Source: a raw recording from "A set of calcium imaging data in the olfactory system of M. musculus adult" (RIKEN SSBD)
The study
In vivo two-photon GCaMP imaging at several stages of the mouse olfactory system, comparing activity during nasal airflow (natural breathing, artificial sniffing or continuous flow) and during odors at several dilutions.

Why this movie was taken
It is one trial of a series with acetophenone or guaiacol under periodic or continuous airflow. Here the labels suggest acetophenone 1:100 with periodic airflow, one artificial sniff per 0.6 s. The target is mitral/tufted cells, inferred to be their dendrites in glomeruli; GCaMP variant not recorded. Both panels show the same 509 x 24 µm strip (0.66 µm per displayed pixel). Top, gray: fluorescence, fixed contrast. Bottom: dF/F against the mean of 47-52 s, blurred by 4 µm: black no change, red +30%, yellow +80%, white +150% or more, blue -25%, cyan -50%. There are 207 frames, 0.106 s apart, each the mean of 3 scans, covering 47.0-68.8 s of a 76 s recording. Stimulus times are not recorded; odor onset near 54 s is only inferred from sampled trials of the series, and offset is unknown. There is no breathing trace, and no motion or bleaching correction, so tissue shifts can mimic dF/F changes.

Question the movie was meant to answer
Does fluorescence in this strip change with the sniff cycle or around the inferred odor time, and if so where, when and in which direction?

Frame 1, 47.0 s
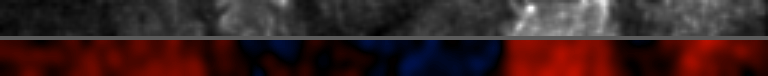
The strip crosses the glomerular layer of the olfactory bulb, where the apical tufts of mitral and tufted cells receive glutamate from sensory axons. In the mouse, each glomerulus collects axons carrying one receptor type, so its sister cells share an input, while periglomerular and short-axon cells inhibit it and its neighbours. Depolarisation and spikes let calcium into the dendrites, and GCaMP reports this with a lag. Airflow alone can drive many glomeruli, since olfactory sensory neurons also respond to mechanical pressure (about half of glomeruli in sensory-axon imaging, PMC13116878). The experiment asks how that sniff-driven rhythm combines with an odor, probably acetophenone here.

The odor has presumably not arrived, so this is the airflow-only state, and it is already uneven. The brightest compartment, about 70 µm wide and probably one glomerulus, is roughly 20% above its own 47-52 s mean. Tissue at both ends of the strip is raised by about 10%, whereas the dim neuropil beside the bright glomerulus and the other distinct, paler glomerulus lie near their means. Because that mean spans about eight sniffs, the raised glomeruli may be near the peak of a sniff response while others are out of phase or unresponsive. One frame cannot separate this from slow drift or tissue movement; recurrence every 0.6 s, about six frames, would.

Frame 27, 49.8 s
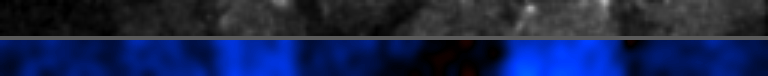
The airflow rhythm appears to be driving mitral/tufted tufts up and down together, with no odor yet presumed. The bright glomerulus swings from about 20% above its mean to about 20% below it within 0.3 s, is raised again by 48.8 s, and is about 24% low at 49.8 s. The lows at 47.4, 48.0 and 49.8 s fit a 0.6 s cycle, too fast for slow drift. Probably each sniff excites sensory axons, and tuft calcium is cleared before the next.

The paler glomerulus follows the same rhythm with nearly the same amplitude and nearly together with the bright one, though at 48.4 s it is still 12% up when the bright one has fallen to 6%. Its sister cells may peak slightly later in the sniff. The dim neuropil beside the bright glomerulus runs weakly opposite, by only about 4%, possibly from lateral inhibition or a different phase. Landmarks hold their lateral position to well under a micrometre, though focus shifts locked to breathing or airflow remain possible.

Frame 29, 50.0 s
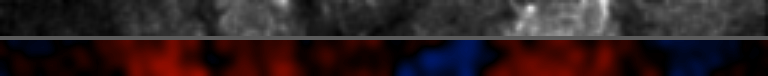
The mitral/tufted tufts are on the upstroke of a new sniff response, and the bright glomerulus starts it slightly ahead of the paler one. By 49.9 s the bright glomerulus has regained nearly half its deficit, while the paler one is still about 20% below its mean. By 50.0 s both are above their means, by roughly 7-10%. The paler glomerulus therefore trails by less than one frame here, a lag of a few tens of milliseconds that could come from slower recruitment of its axons or local inhibition delaying its cells. The rise takes only 0.2 s, as expected if a burst of axonal input lets calcium into the tufts faster than it is cleared.

Dimmer tissue beyond the paler glomerulus also rises, but the neuropil beside the bright one falls about 5% below its mean, repeating its opposite swing. Lateral inhibition could cause this, or a sniff-locked focus shift; the lag between the two glomeruli is too small to exclude one shared movement.

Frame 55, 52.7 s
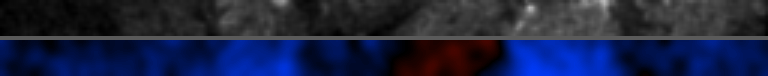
The mitral/tufted tufts keep following the airflow, with no sign yet of an added odor drive. The bright glomerulus is low at 50.4, 51.0 and 52.7 s and raised at 51.3 and 51.8 s, which fits the same 0.6 s cycle. Its swings stay about as large as before, so sniff-evoked calcium is still cleared between sniffs without building up.

The paler glomerulus again trails slightly. At 51.3 s, late in a sniff response, it is more strongly raised, at about 17% against 9%. At 51.8 s, early in the next, the bright one leads. The tissue beyond the bright glomerulus, on its other side from the paler one, also pulses, and its peaks vary more, reaching about 20% at 50.7 s.

The dim neuropil tends to rise as the glomeruli fall, reaching 5-9% near the troughs at 50.4, 51.5 and 52.7 s, but not at every trough. Lateral inhibition during sniffs could explain that, but dimming across most of the strip at once leaves a shared sniff-locked focus shift possible.

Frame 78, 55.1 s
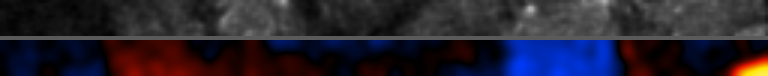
Odor input has probably begun to reach the mitral/tufted tufts, just as a new sniff response is due. Up to 54.9 s the strip still follows the airflow: both distinct glomeruli are raised at 53.1 s, fall nearly 25% below their means at 54.0 s, recover by 54.3 s and peak again at 54.9 s.

At 55.1 s this pattern breaks. A small compartment cut off by the strip's end, beyond the bright glomerulus, jumps by roughly 80% in its core, well above any sniff swing so far, after only ordinary sniff swings of about 5%. It may be the edge of a glomerulus whose receptor binds the odor strongly. It also leads in other odor trials of this series.

The bright glomerulus is about 20% low, at its expected trough, but the paler one is already at its mean and the tissue beyond it is about 10% up. Both would normally be low here, so odor drive may be starting their rise early. One shared focus shift explains this poorly, though local movement at the edge remains possible until the rise recurs or lasts.

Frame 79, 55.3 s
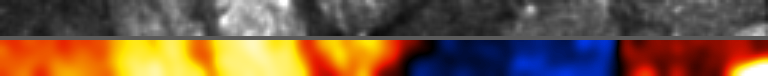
A strong, probably odor-evoked excitation now sweeps through part of the mitral/tufted population, but not all of it. Within a single 0.1 s frame the paler glomerulus climbs from near its mean to about 110% above it and outshines the usually brighter one. The adjoining tissue reaches about 95%, the farthest tissue nearly 50%, and the compartment on its other side, toward the bright glomerulus, about 60%. These rises are several times any sniff swing, so a burst of odor-activated sensory axons is probably adding to airflow drive. The compartment at the strip's end climbs further, to 150% or more in its core, making local movement an unlikely explanation for its earlier rise.

The bright glomerulus stays about 15% below its mean, and the neuropil beside it also dips slightly. Its sister cells may receive little odor input, or lateral inhibition recruited by active neighbours may be holding them down. However, this is near a sniff trough, so suppression needs a missed peak to confirm it. The tissue beyond the bright glomerulus rises by about 15%, either from weak drive or from out-of-focus fluorescence of strongly active tufts.

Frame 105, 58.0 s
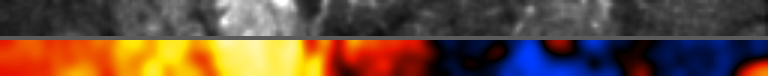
The odor, probably still present, now drives the mitral/tufted tufts sniff by sniff. The paler glomerulus exceeds 150% by 55.4 s and stays near or above it through two sniffs, then pulses every 0.6 s between about 150% and 70%. The adjoining and farthest tissue pulse with it from the first sniff. The farthest tissue adapts: its peaks fall from about 145% at 56.0 s to 75% by 57.8 s. Such rebounds suggest axonal input renewed by each sniff, with calcium not fully cleared between them.

The bright glomerulus misses its peaks, averaging 10-27% below its mean. That is close to its airflow-only trough, so lost airflow drive explains much of it; only part of it, about 30-38% down, goes clearly lower, as inhibition would predict. In other mice, suppressed tufts nearly always received less glutamate too (PMC8059884).

The tissue beyond it flares to about 40% at 55.5 s, then drops below its mean and nearly loses its rhythm. The compartment between the glomeruli falls from 108% to about 27% by 56.1 s, then pulses opposite to the paler one. Its changed texture and new puncta leave a focus shift possible.

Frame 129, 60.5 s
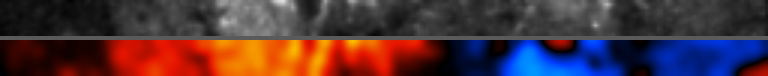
The odor-excited mitral/tufted tufts keep pulsing once per sniff, and the regions now differ in how well they hold up. The paler glomerulus peaks at about 145% at 58.4 s and 140% at 59.1 and 59.6 s, with troughs near 62% between, then sinks to about 53% at 60.5 s. Its rhythm is steady, with only a slow decline, so airflow probably gates a nearly constant odor input. The farthest tissue instead keeps adapting, with peaks falling from about 70% to 43% and troughs almost back to its mean, and the compartment at the opposite end pulses at about half its first height. Such decrement fits sensory neurons adapting to the odor by receptor type; glutamate signals in other mice show the same diversity (PMC8059884).

The bright glomerulus stays below its mean at every phase, but a small swing of about 5-10% persists and its highest point rises to about 7% below the mean at 59.7 s. One small inner patch is already slightly above its mean, so the suppression is neither uniform nor complete. The compartment between the glomeruli still swings oppositely, but puncta sharpen near troughs, so a sniff-locked focus shift may contribute.

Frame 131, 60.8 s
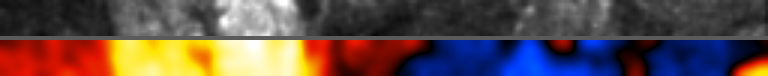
A new sniff re-excites the odor-responsive mitral/tufted tufts almost to their earlier peak, so the deeper trough at 60.5 s did not mean that the odor was fading. The paler glomerulus climbs from about 53% above its mean to 85% and then 130% within 0.2 s, inside stable borders. The adjoining tissue reaches about 95%, and the compartment at the opposite end also climbs. Sensory axons therefore probably still deliver a strong burst per sniff, little changed from the sniffs before.

The farthest dim tissue barely changes at first, then rises to about 25%, far below its first peaks, as expected of a more strongly adapted input; later recruitment or out-of-focus light could also contribute.

The bright glomerulus averages about 15-20% below its mean throughout this upstroke, so it still misses the sniff. The compartment between the glomeruli again falls as its neighbour rises. Inhibition fits, but a punctum in the bright glomerulus fades simultaneously, so a sniff-locked focus shift may contribute.

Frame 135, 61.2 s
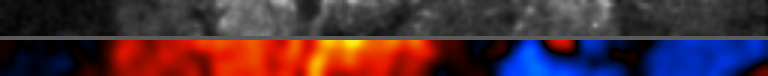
The odor-excited mitral/tufted tufts finish one sniff response and then clear more calcium than at any trough since the odor began. The paler glomerulus holds near its peak until 60.9 s, then falls from about 130% to 35% above its mean by 61.2 s. The adjoining tissue falls from about 100% to 20%, and both the farthest tissue and the compartment at the opposite end reach their means. Because all of these drop together below their earlier troughs, a missing or weaker odor burst is more likely than a gradual change in one glomerulus; calcium extrusion and perhaps feedback inhibition shape the fall.

The bright glomerulus swings from about 15% below its mean to almost level with it at 61.0 s and back, its largest swing since the odor began, so suppression is already weakening.

The compartment beside the paler glomerulus instead climbs from about 15% to 50% by 61.1 s. Release from lateral inhibition could explain this, but puncta sharpen there simultaneously, making a sniff-locked focus shift at least as likely.

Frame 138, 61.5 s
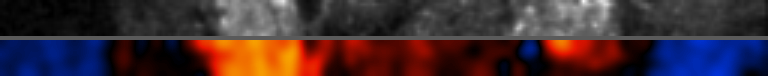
The odor-driven pattern is breaking up: the suppressed mitral/tufted tufts recover while excitation narrows to the paler glomerulus. That glomerulus bottoms out near 17% above its mean at 61.3 s, its lowest since the odor response began, then starts the next sniff's rise, reaching about 55% by 61.5 s. The adjoining tissue does not join in, falling steadily to its mean; the farthest tissue drops about 10% below its mean, and the compartment at the opposite end loses its raised signal. The broad excitation has lasted about six seconds, the same span as in other trials of this series, so the odor has probably just ended.

The bright glomerulus climbs from about 15% below its mean to about 10% above it, more than its small swing under suppression. It starts at 61.3 s, before the paler one turns upward. Returning airflow drive as the odor ends, or waning lateral inhibition, could explain this. Its edge puncta sharpen too, so a focus shift may contribute; recurrence on later sniffs would favor recovery.

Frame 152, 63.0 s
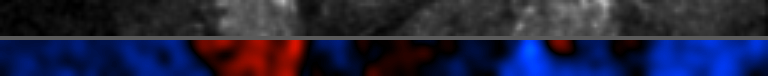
Odor drive is draining from the mitral/tufted tufts, and the airflow rhythm is taking over again in some of them. The paler glomerulus still pulses, but reaches only about 65% above its mean at 61.6 and 62.1 s, half its earlier peaks, then about 45% at 62.8 s and 15% at 63.0 s. Neither the adjoining tissue nor the compartment at the opposite end shows a strong response again over two more sniffs, so they were not merely late. Odor has probably ended, with the most strongly driven glomerulus decaying last, perhaps because lingering odorant still activates its sensitive receptor.

The bright glomerulus is raised by about 20% at 62.0 and 62.7 s and low at 61.7 and 63.0 s, close to the airflow-only swing. This recurrence favors recovery, although a patch at its edge only just regains its mean and puncta still sharpen with each rise, so a focus shift may contribute. The paler glomerulus peaks about one frame after the bright one, a clearer lag than before the odor. The tissue beyond the bright glomerulus stays about 15-20% low with almost no rhythm, so airflow drive has not returned there.

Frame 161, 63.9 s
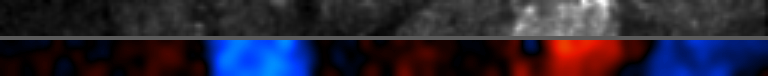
The most strongly odor-driven mitral/tufted tufts pass from excitation into a deep after-response depression, while the airflow rhythm continues next door. The paler glomerulus falls from about 15% above its mean at 63.0 s to its mean at 63.1 s, then to about 30% below by 63.7 s, deeper than its airflow-only troughs, and is still there at 63.9 s.

The bright glomerulus meanwhile peaks near 63.2 s, dips at 63.5-63.6 s and is raised again by 63.8 s, so airflow is still arriving on the 0.6 s cycle. The paler glomerulus shows no clear upstroke with either sniff. Its sensory neurons may be adapted, or presynaptic and local inhibition may outlast the odor. Because its reference mean includes sniff responses, loss of airflow drive could explain part of the undershoot, but not the fall below the former troughs.

Adjoining tissue still rises by about 10-15% with sniffs, while tissue toward the opposite end stays about 15-20% low. A shared focus shift cannot explain these separate time courses.

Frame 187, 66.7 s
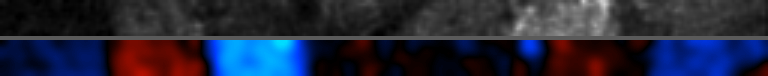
The most strongly odor-driven mitral/tufted tufts stay depressed while some neighbours return to the airflow rhythm. The paler glomerulus deepens to about 36% below its mean by 64.4 s and 40% by 66 s, holding there through 66.7 s with a sniff swing of only 2-3%, against about 18% before the odor. This is well below its airflow-only troughs, so lost airflow rhythm alone falls short. Its sensory neurons may be adapted, as after longer odor exposure in mice (30 s, PMC4585128), or lasting inhibition or afterhyperpolarisation may lower resting calcium.

The adjoining tissue, also strongly odor-excited, swings from about 15% above its mean at 64.4 s to 9% below at 65.3 s and about 20% above at 65.6 s, as large as before the odor. The bright glomerulus is low at that same trough and reaches about 20% at 66.3 s. Strong odor drive alone therefore does not predict lasting depression.

The neuropil between the glomeruli rises slightly at the 65.3 s trough, as before, so a sniff-locked focus shift remains possible. Tissue beyond the bright glomerulus stays about 15-20% low and barely pulses; the farthest tissue, near its mean, barely pulses too.

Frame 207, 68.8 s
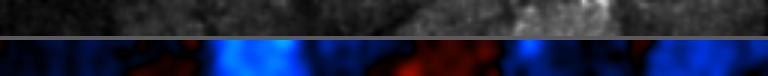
Airflow still drives some mitral/tufted tufts at the end of the movie, but several regions have lost its rhythm, not only the most strongly odor-driven one. The tissue adjoining the paler glomerulus and the bright glomerulus both reach about 20% above their means at 67.4 s, fall below them at 67.1, 67.7 and 68.3 s, and are raised at 68.0 s, fitting the 0.6 s cycle at close to their former amplitudes. The compartment between the two glomeruli also keeps its small swing.

The paler glomerulus stays about 35-40% low, easing to 27% at 68.6 s, with only a trace of sniff modulation, so slow recovery may be starting. The farthest tissue and the compartment at the opposite end, both strongly odor-excited and adapted, hardly pulse, and neither does the tissue beyond the bright glomerulus, which stays about 15% low after a brief odor response. Receptor-specific adaptation of sensory neurons fits this patchwork better than inhibition spreading from one site, though presynaptic inhibition remains possible.

The low patch at the bright glomerulus's edge swings with its neighbours, so its baseline has dropped while its sniff modulation survives; a small lasting tissue shift could do this too. The neuropil beside it still rises at some troughs, so a sniff-locked focus shift remains unresolved.

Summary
In each glomerulus, sensory axons carrying one receptor type excite the tufts of sister mitral/tufted cells, while local interneurons inhibit them and their neighbours. GCaMP reports the resulting tuft calcium. Until about 55 s, airflow alone appears to drive both distinct glomeruli, which swing about 20% above and below their means every 0.6 s, the paler one only some 25 ms later.

From 55.1 s, probable odor input splits the population. The paler glomerulus exceeds 150% by 55.4 s; adjoining and farthest tissue and a compartment at the strip's end are also strongly excited. All pulse once per sniff. The paler glomerulus holds peaks near 130-150%, while the farthest tissue and end compartment adapt. The tissue beyond the bright glomerulus flares to 40%, then falls below its mean. The bright glomerulus loses most of its rhythm and averages about 20% below its mean.

At 61.2 s, six seconds after onset, the broad excitation ends. The bright glomerulus regains its rhythm; the paler one keeps pulsing until 63 s, then falls to 30-40% below its mean and stays low.

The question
The movie answers mostly. Around the inferred odor time, fluorescence changes in opposite directions: the end compartment rises first (55.1 s), then the paler glomerulus and most tissue near it (55.3 s), while the bright glomerulus misses its peaks until 61.4 s. A repeat acetophenone trial shows the same pattern, whereas guaiacol excites the bright glomerulus strongly, so its suppression is odor-specific.

Fluorescence follows the sniff cycle before, during and after the odor. In continuous-flow trials the pre-odor rhythm nearly vanishes, so it depends on pulsed airflow. Pressure-locked focus shift is not excluded, although the neuropil beside the bright glomerulus still opposes the odor pulses under continuous flow. Stimulus times are missing, so latencies remain inferred.

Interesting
1. The paler glomerulus stays depressed for over five seconds, below its former troughs, though strongly excited adjoining tissue recovers its rhythm. It also falls about 20% under continuous flow, so lost rhythm alone is not the cause. Sensory-neuron adaptation (as after 30 s of odor, PMC4585128) or presynaptic inhibition could be. I am confident of the depression, unsure of its cause. Imaging axon calcium and glutamate release, with and without GABA-B block, would test it.

2. The bright glomerulus loses its airflow response during the odor. Its average level is close to its airflow-only trough, and under continuous flow it shows little sustained fall, so lost airflow drive may matter more than lateral inhibition. Suppressed tufts in other mice nearly always received less glutamate (PMC8059884). Imaging its axons, then silencing short-axon cells, would separate the two.

3. After the odor, airflow rhythm returns in the bright glomerulus and adjoining tissue but stays weak in the paler glomerulus, the farthest tissue, the end compartment and the tissue beyond the bright glomerulus. Receptor-specific adaptation of both odor and mechanical responses could explain this; my confidence is moderate. Recording longer, with axon imaging, would show whether each recovers at its own rate.

